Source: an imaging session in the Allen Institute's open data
# A motor cortex neuron that earns water alone and drinks in company

For 35 minutes, a mouse's water supply depended on one neuron in its motor cortex. When the cell fired, a spout moved towards the mouth. One might expect such a cell to be most active while earning water. This one was most active afterwards. About three quarters of its above-threshold signal came once the water had been delivered, and only about a tenth came when it could move the spout.

The cell had two ways of firing. While the mouse waited, it gave brief bursts at irregular times, almost unaccompanied by the 19 other recorded cells. Those bursts won the water. When the mouse drank, the same cell fired for seconds together with up to five others, while six grew quieter. The earning burst showed no sign of being a rehearsal of drinking.

## The circuit and the task

Layer 2/3 of motor cortex is a network of interconnected excitatory neurons that combines sensory and other long-range input and passes its activity to the deeper output layers. In ordinary movement it is hard to say what any one of these cells contributes. A brain–computer interface settles that by design: one "conditioned neuron" controls the outcome, and the brain has to find a way to drive it.

Here 20 hand-picked cells were imaged 125 µm deep in the primary motor cortex of a head-fixed, nine-month-old female mouse. Her excitatory neurons carried the calcium indicator GCaMP6s. Activity is given below as a percentage of each cell's resting fluorescence. Imaging of this kind misses most single spikes (Huang and colleagues, eLife, 2021), so the large signals described here almost certainly represent groups of spikes.

Each trial began with a tone and the spout out of reach. Whenever the conditioned neuron rose more than about 65% above rest, the spout advanced, faster for stronger signals and with a lag of about half a second. If it covered 6 mm within ten seconds, a lick released water. After a reward, the next trial could not begin until the neuron had quietened. The threshold never changed, and the mouse was rewarded on 99 of 157 trials.

In this task mice typically improve within tens of trials, and the conditioned neuron increases its activity more than the cells around it (Daie and colleagues, bioRxiv preprint, 2026, which may include this mouse). The measurements that follow come from one session in one mouse. The mechanisms offered for them are interpretations.

## The conditioned neuron fires twice for each reward

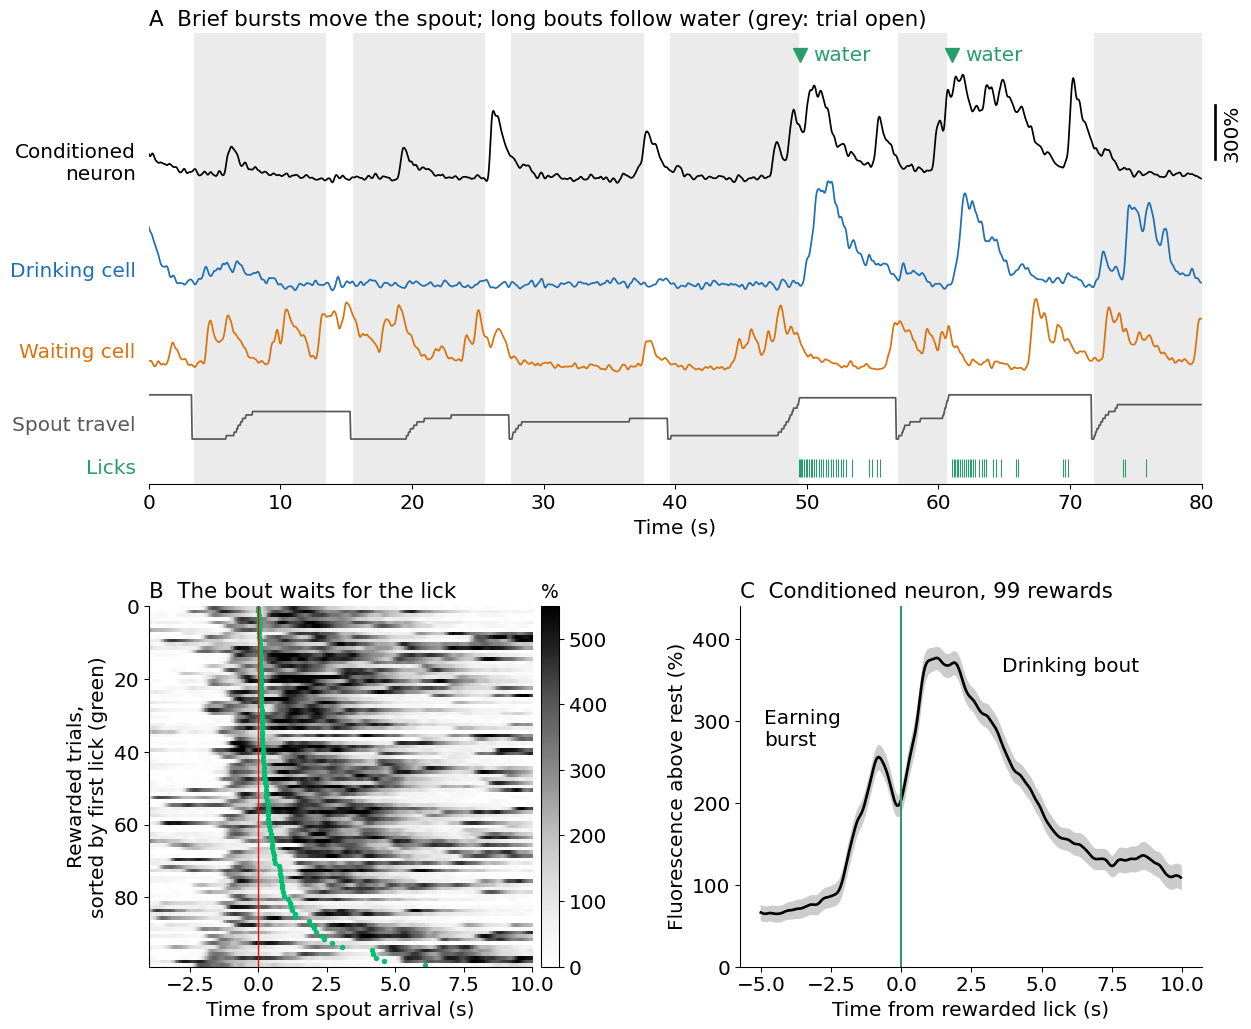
The first event was the earning burst, a jump in fluorescence with a median size of about 290%. An isolated burst peaked within 0.3 seconds and decayed with a time constant of 1.0 second, as expected from a short volley of spikes followed by the fading of the indicator. One burst was usually enough. Of the 99 successes, 69 involved a single burst and 26 involved two. The spout typically arrived 1.2 seconds after the final burst began. Of the 56 trials in which it never arrived, 32 had no burst. In the other 24 the burst was too small or badly timed, as in the first three trials of panel A.

The second event was the drinking bout, which followed 88 of the 99 rewards and usually contained two or more burst-like surges. After a reward the cell reached a median peak of about 500% and spent about four seconds above 200%. This was new firing. The average signal had already begun to fall from the earning burst when the tongue touched the spout, and it then climbed again (panel C). Daie and colleagues attributed the growth of reward-period activity in their conditioned neurons to activity lingering from before the reward. In this cell, lingering cannot account for what happens after the lick.

The bout followed the lick rather than the arrival of the spout. Usually the two were only 0.3 seconds apart, but on 19 trials the mouse waited more than a second. On those trials the neuron's average signal kept falling after the spout arrived and rose again only when licking began (panel B).

In all, 74% of the cell's above-threshold signal fell between a reward and the end of that trial, against 11% in the periods when it could bring the spout closer. The rules widen this gap, because a good burst ends the earning period while firing prolongs the period after reward. Even so, the first five seconds after rewards held 59% of the signal in a quarter of the session.

The bout also slowed the task. A trial could end 1.4 seconds after reward, but the neuron held it open for a median of 6.6 seconds. The extra time added up to nine of the 35 minutes, though only about two of those came after the trial's last lick. The likely cause is strong input related to consuming water, which the cell receives whether or not firing is useful. The bout was present from the first few rewards and did not shrink.

## Drinking switches the network between two groups of cells

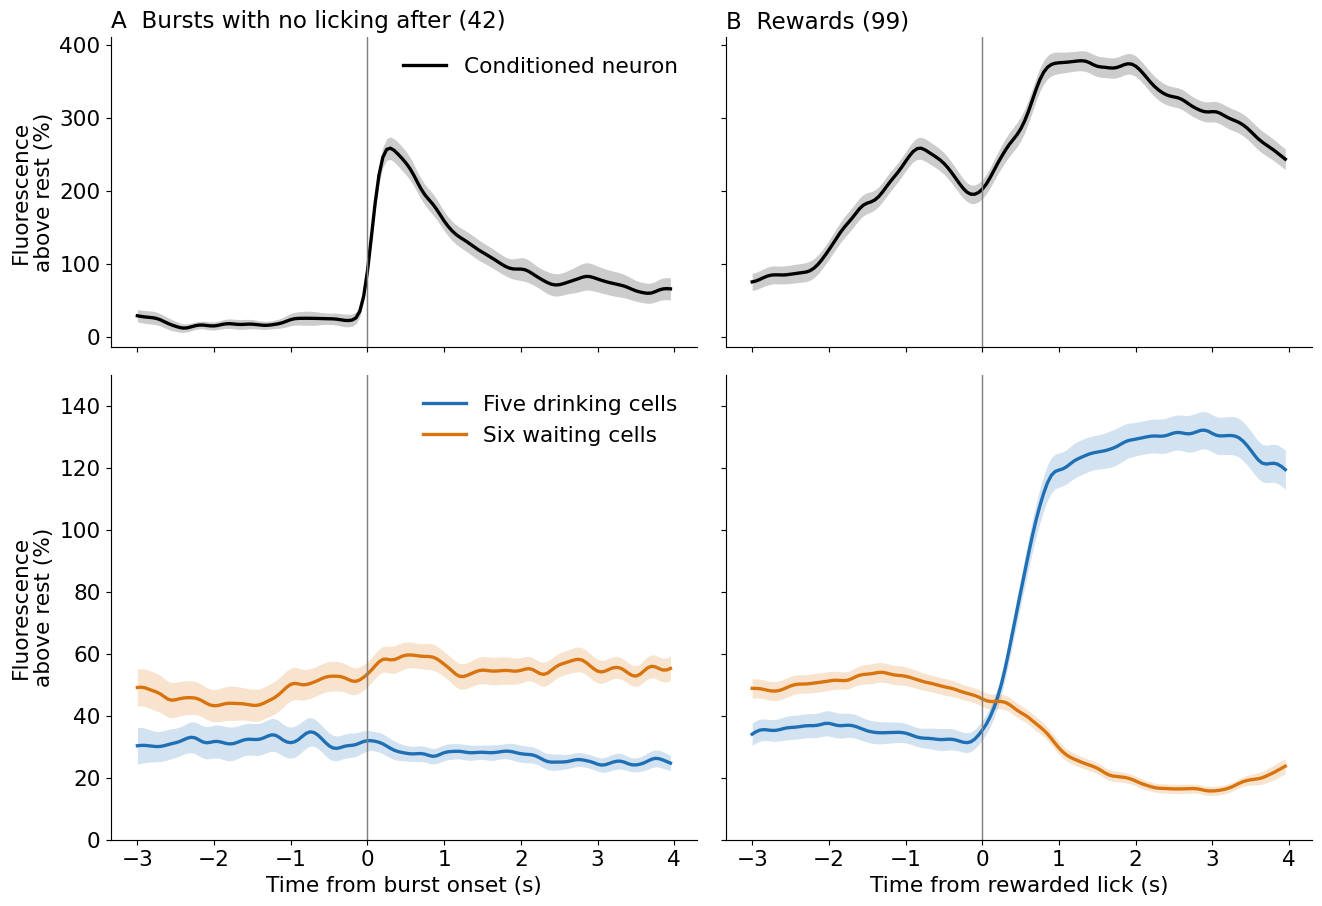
Of the 19 other cells, five became more active on average during drinking and six became less active (panel B; shading is the standard error). The five "drinking cells" gained between 24% and 230% of their resting fluorescence. The three strongest rose after about nine rewards in ten, whereas the weakest owed its average to 13 rewards, most of them early. Four reached half of their response 0.4 to 0.6 seconds after the rewarded lick, much like the conditioned neuron, and the fifth took 1.2 seconds. When the mouse was slow to collect, the three strongest also waited for the lick.

The six "waiting cells" did the opposite. The two clearest fired repeatedly while the spout was out of reach, then dropped by 65% and 40% of their resting fluorescence during drinking. A third, which fired more sporadically, dropped by 36%. The other three dropped by only 8 to 21%, little enough that light from surrounding tissue or movement could contribute. Of the remaining eight cells, seven showed no convincing sustained change, and one is discussed below.

Licking does shake the brain. It brightened one nearly silent cell and dimmed another by 6 to 7% for about a second. The large responses were many times bigger and lasted longer, and sideways brain movement explained no more than a tenth of the variance in any cell.

The probable mechanism is a shared input that arrives with consumption and excites one set of cells. Local inhibitory neurons, invisible here, could then suppress the other set. Alternatively, the waiting cells may simply lose their drive when the mouse stops doing whatever she does while waiting.

Whether the drinking cells signal water or tongue movement remains open. Lick-related neurons are known to be common in mouse motor cortex, and responses to reward independent of licking were rare in one large survey of frontal and olfactory areas (Ottenheimer and colleagues, eLife, 2023). Here, later runs of licking without fresh water evoked much weaker responses in the drinking cells, but they also contained fewer than half as many licks. Rare attempts at a spout that had stopped just short gave conflicting answers. Once, a few dry licks fully recruited the strongest drinking cell. Another time, 13 dry licks recruited neither that cell nor the conditioned neuron.

## The earning burst leaves the drinking cells silent

A cell that fires so strongly during drinking suggests an easy strategy. The mouse could lick the air, or prepare to, and let the drinking network pull the spout in. The drinking cells should then accompany each earning burst.

They did not. Across 107 bursts that began away from licking, the three strongest drinking cells changed by between −4% and +4% in the first 0.7 seconds. Over the same interval after a rewarded lick, they rose by 38 to 58%. When a burst was not followed by licking, the group stayed flat for seconds (panel A above). The small brain movement that accompanies licking was also absent at burst onset. Licks registered only on contact with the spout, however, so slight mouth movements are not excluded.

The conditioned neuron's apparent partnerships came mostly from switching on at the same rewards. Over the whole session its activity correlated with those three cells at 0.43 to 0.52. During waiting, the correlations were only 0.06 to 0.07, and even in mid-drink they were just −0.03 to 0.23. On the 11 rewards when it gave no bout, the strongest drinking cell responded as much as ever. Cells that look like a tightly bound assembly on average were largely independent from moment to moment.

Two cells did rise with the bursts. The strongest waiting cell gained about 22%. Another cell appeared to follow both bursts and bouts, but this part of its signal was a copy of the conditioned neuron's at roughly one-twentieth scale. That is most simply explained by stray light.

The likeliest reading is that two different inputs converge on the conditioned neuron, one shared with the drinking cells and one not. It also appears that a burst in this neuron is too weak an influence to ignite its drinking partners. The burst is solitary only within a small sample, however. It could belong to an unrecorded group of cells, or to a paw or whisker movement that nobody measured.

## The bursts ignore the start of the trial

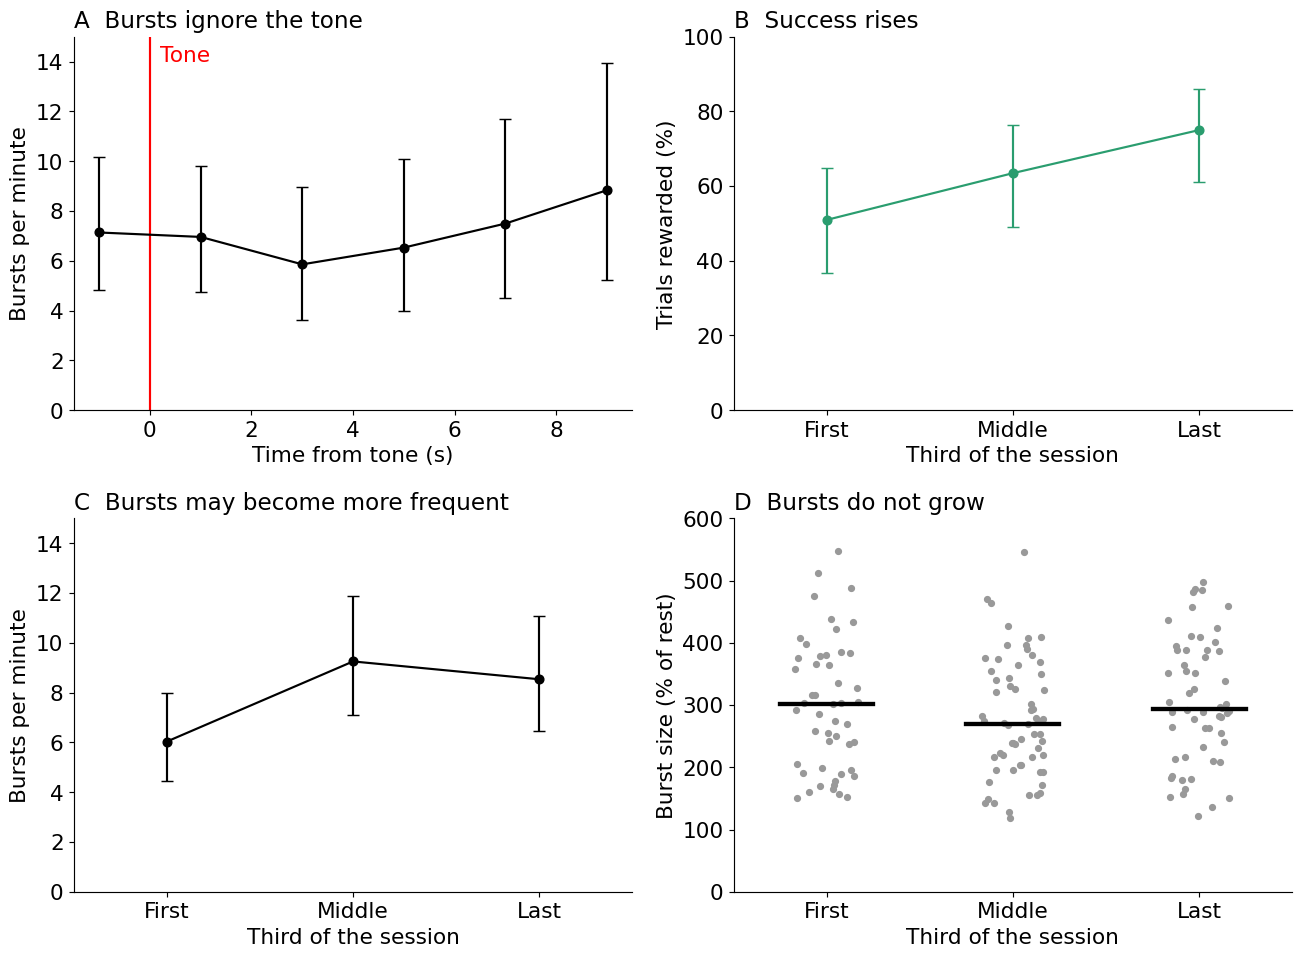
A command issued on cue should cluster after the tone. Outside licking, the neuron produced 7.1 bursts per minute in the two seconds before the tone and 7.0 in the two seconds after it. The rate stayed between 5.9 and 8.8 for the rest of the trial, with no detectable dependence on time (p = 0.87; panel A, where bars are 95% confidence intervals). No other cell changed on average by more than about 8% in the second after the tone.

Some quick successes were won before the trial began. Counting periods of licking too, bursts came at ten per minute in the two seconds before the tone. On 26 of the 99 rewarded trials, the last burst before the spout arrived had started then, and its slowly fading fluorescence carried the spout in. Nineteen of these came straight after another reward, so some may have been late echoes of drinking. Even so, success did not run in streaks. The mouse succeeded on 64% of trials after a success and 63% after a miss.

Pooled over the session, the cell behaved much like a generator of randomly timed events, and the task demanded little more. At seven bursts a minute, a ten-second window will contain at least one about seven times in ten. Selection probably contributes too, because conditioned neurons in this protocol are chosen for being active but only weakly responsive to trial onset (Daie and colleagues).

## Success improved without larger bursts

The mouse succeeded on 51%, 63% and 75% of trials in successive thirds of the session (trend p = 0.015; panel B above). Her income rose from 2.3 to 3.2 rewards per minute. The gain came later than is typical of this task, mostly after the eightieth trial. Successful trials did not get steadily faster: the spout took a median of 3.4, 2.3 and 3.6 seconds to arrive.

The bursts did not grow either. Their median size was about 300%, 270% and 290% across the thirds (panel D). What seems to have changed is how often they came. Counting from two seconds before each tone until the spout arrived or time ran out, the rate went from 6.0 to 9.3 and then 8.5 per minute (panel C). Trials with no burst fell from 32% to 15%. The evidence for a higher rate is only suggestive. The last third exceeded the first by a factor of 1.4, with a confidence interval of 0.95 to 2.1.

A fixed threshold can also reward mere drift, and the neuron's resting fluorescence did brighten by about 10%. But adding that much brightness to the early trials would have rescued only about one of the 25 in which the spout fell short. Drift explains little of the improvement.

A plausible mechanism is that reward made an existing, stereotyped event more likely without changing the event itself. Full-sized bursts were already there in the first trial. A gradual change in arousal or fidgeting could have had the same effect, and without a period in which reward was independent of the neuron, the improvement cannot be proved to be learning.

## One drinking cell responds more after a long gap between rewards

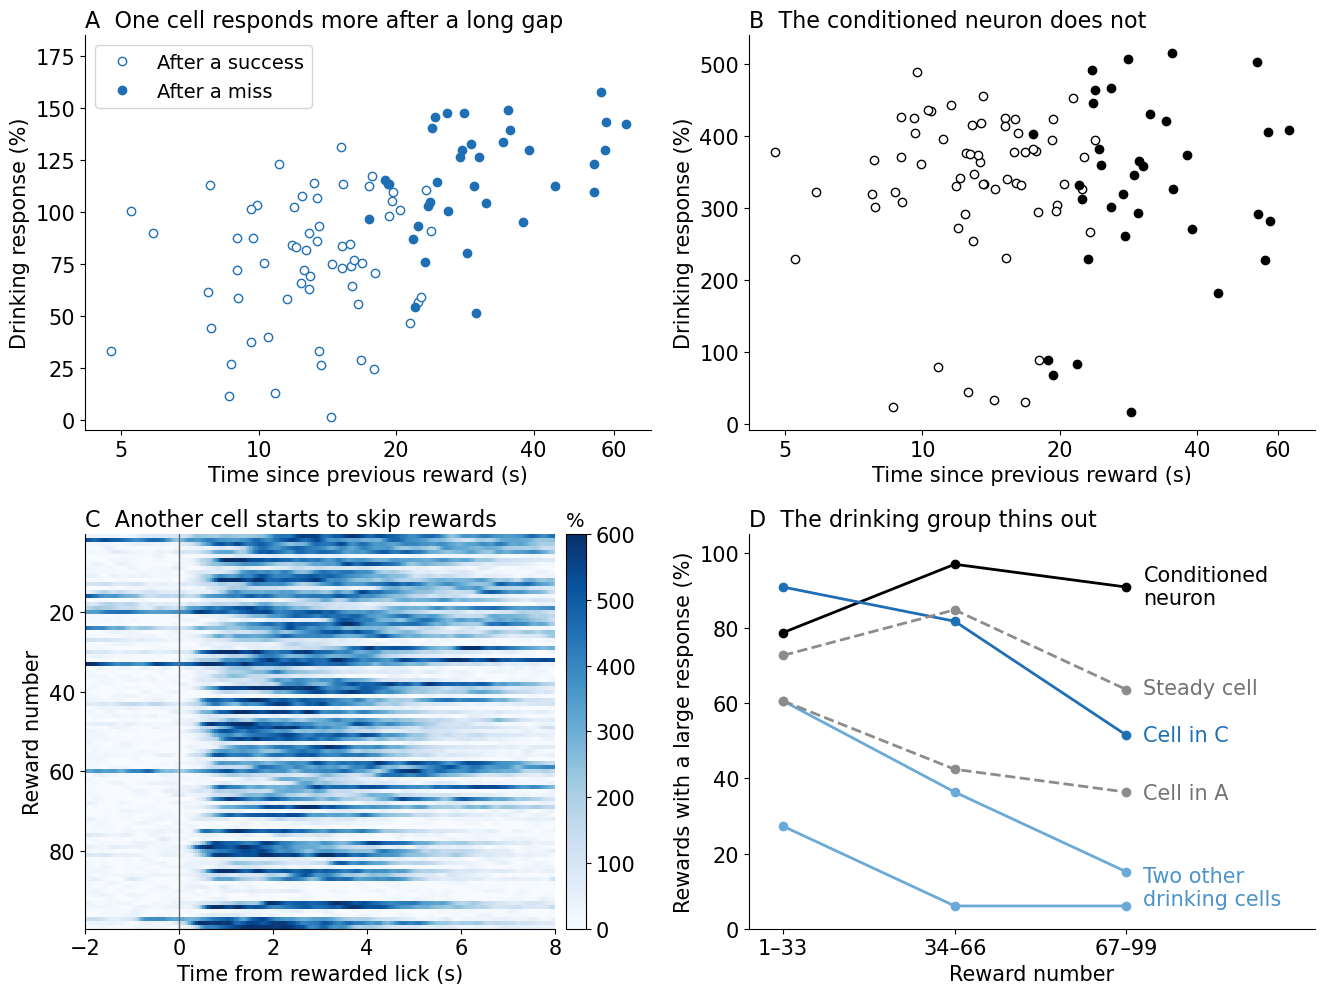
The drinking cells switched on together, but they did not carry the same message. One responded more strongly the longer it had been since the previous reward (panel A). From one to four seconds after the lick, it averaged 68% above rest when the last reward was less than 12 seconds earlier. After a gap of 25 seconds or more, it averaged 122%. The rank correlation with the interval was 0.57, against at most 0.22 for mismatched sequences. The interval predicted 29% of the response variance on held-out trials.

The mouse drank much the same way after short and long gaps, with 18.4 and 19.5 licks in four seconds. The relationship was undiminished after allowing for licks, brain movement, time in the session and leftover fluorescence. It appeared in both halves of the session, though more weakly in the second. One other drinking cell showed a looser version of it (correlation 0.30). The conditioned neuron showed none (0.01; panel B), and neither did the strongest drinking cell.

This cell, or its input, therefore seems to hold a trace of recent events. The simplest mechanism is adaptation, in which each drink depresses the cell or its synapses and recovery is slow. A more ambitious guess is that it signals how welcome or unexpected the water is. Long gaps nearly always included a failed trial, and the previous outcome predicted the response about as well as elapsed time did, so the session cannot choose between these accounts.

## The drinking group thins out over half an hour

On a slower timescale, three of the five drinking cells increasingly skipped rewards (panels C and D). Counting a response as large when it averaged more than 100% above rest, the strongest cell responded to 30 of the first 33 rewards and 17 of the last 33. A second fell from 20 to 5, and a third from 9 to 2. A fourth held steady (24 to 21), and the gap-sensitive cell slipped from 20 to 12 as the gaps shortened. The conditioned neuron went from 26 to 30. Licking declined only slightly, from 20 to 18 licks per four seconds.

The first three responded less often, but not more weakly. Their largest signals were about as big at the end as at the start, which argues against bleaching or loss of focus. The strongest cell became close to all-or-none, giving a response of several hundred percent to one reward and nothing to the next. Its case is nevertheless the least secure. Much of its decline came after the image shifted by about 4 µm at 27 minutes. It also responded more when the mouse was slow to collect, which happened less often late in the session. The other two cells were already declining before the shift.

One guess is that the shared drinking input weakens as thirst or novelty wears off, so that cells with high thresholds miss whole bouts while others carry on. A subtle change in how the mouse positioned her tongue or paws would look the same.

## What this circuit suggests

In this patch of cortex, the dominant division among the recorded cells was between waiting and drinking. The signal that the interface relied on was a minor part of one cell's output, untimed to the tone and unshared with its drinking partners. This cell's strongest response was thus a poor guide to how it controlled the spout.

The order of events invites one further guess. Most successful bursts were followed within a few seconds by prolonged firing of the same neuron. If synapses active during the burst stay modifiable for that long, the drinking bout could help strengthen them. The modest, late improvement seen here is no evidence that it did.

These 20 cells were chosen by hand, so their proportions are not a census of layer 2/3. Their positions were unavailable, as were pupil size and body movement. The source of the solitary bursts is the main thing this session leaves unknown.

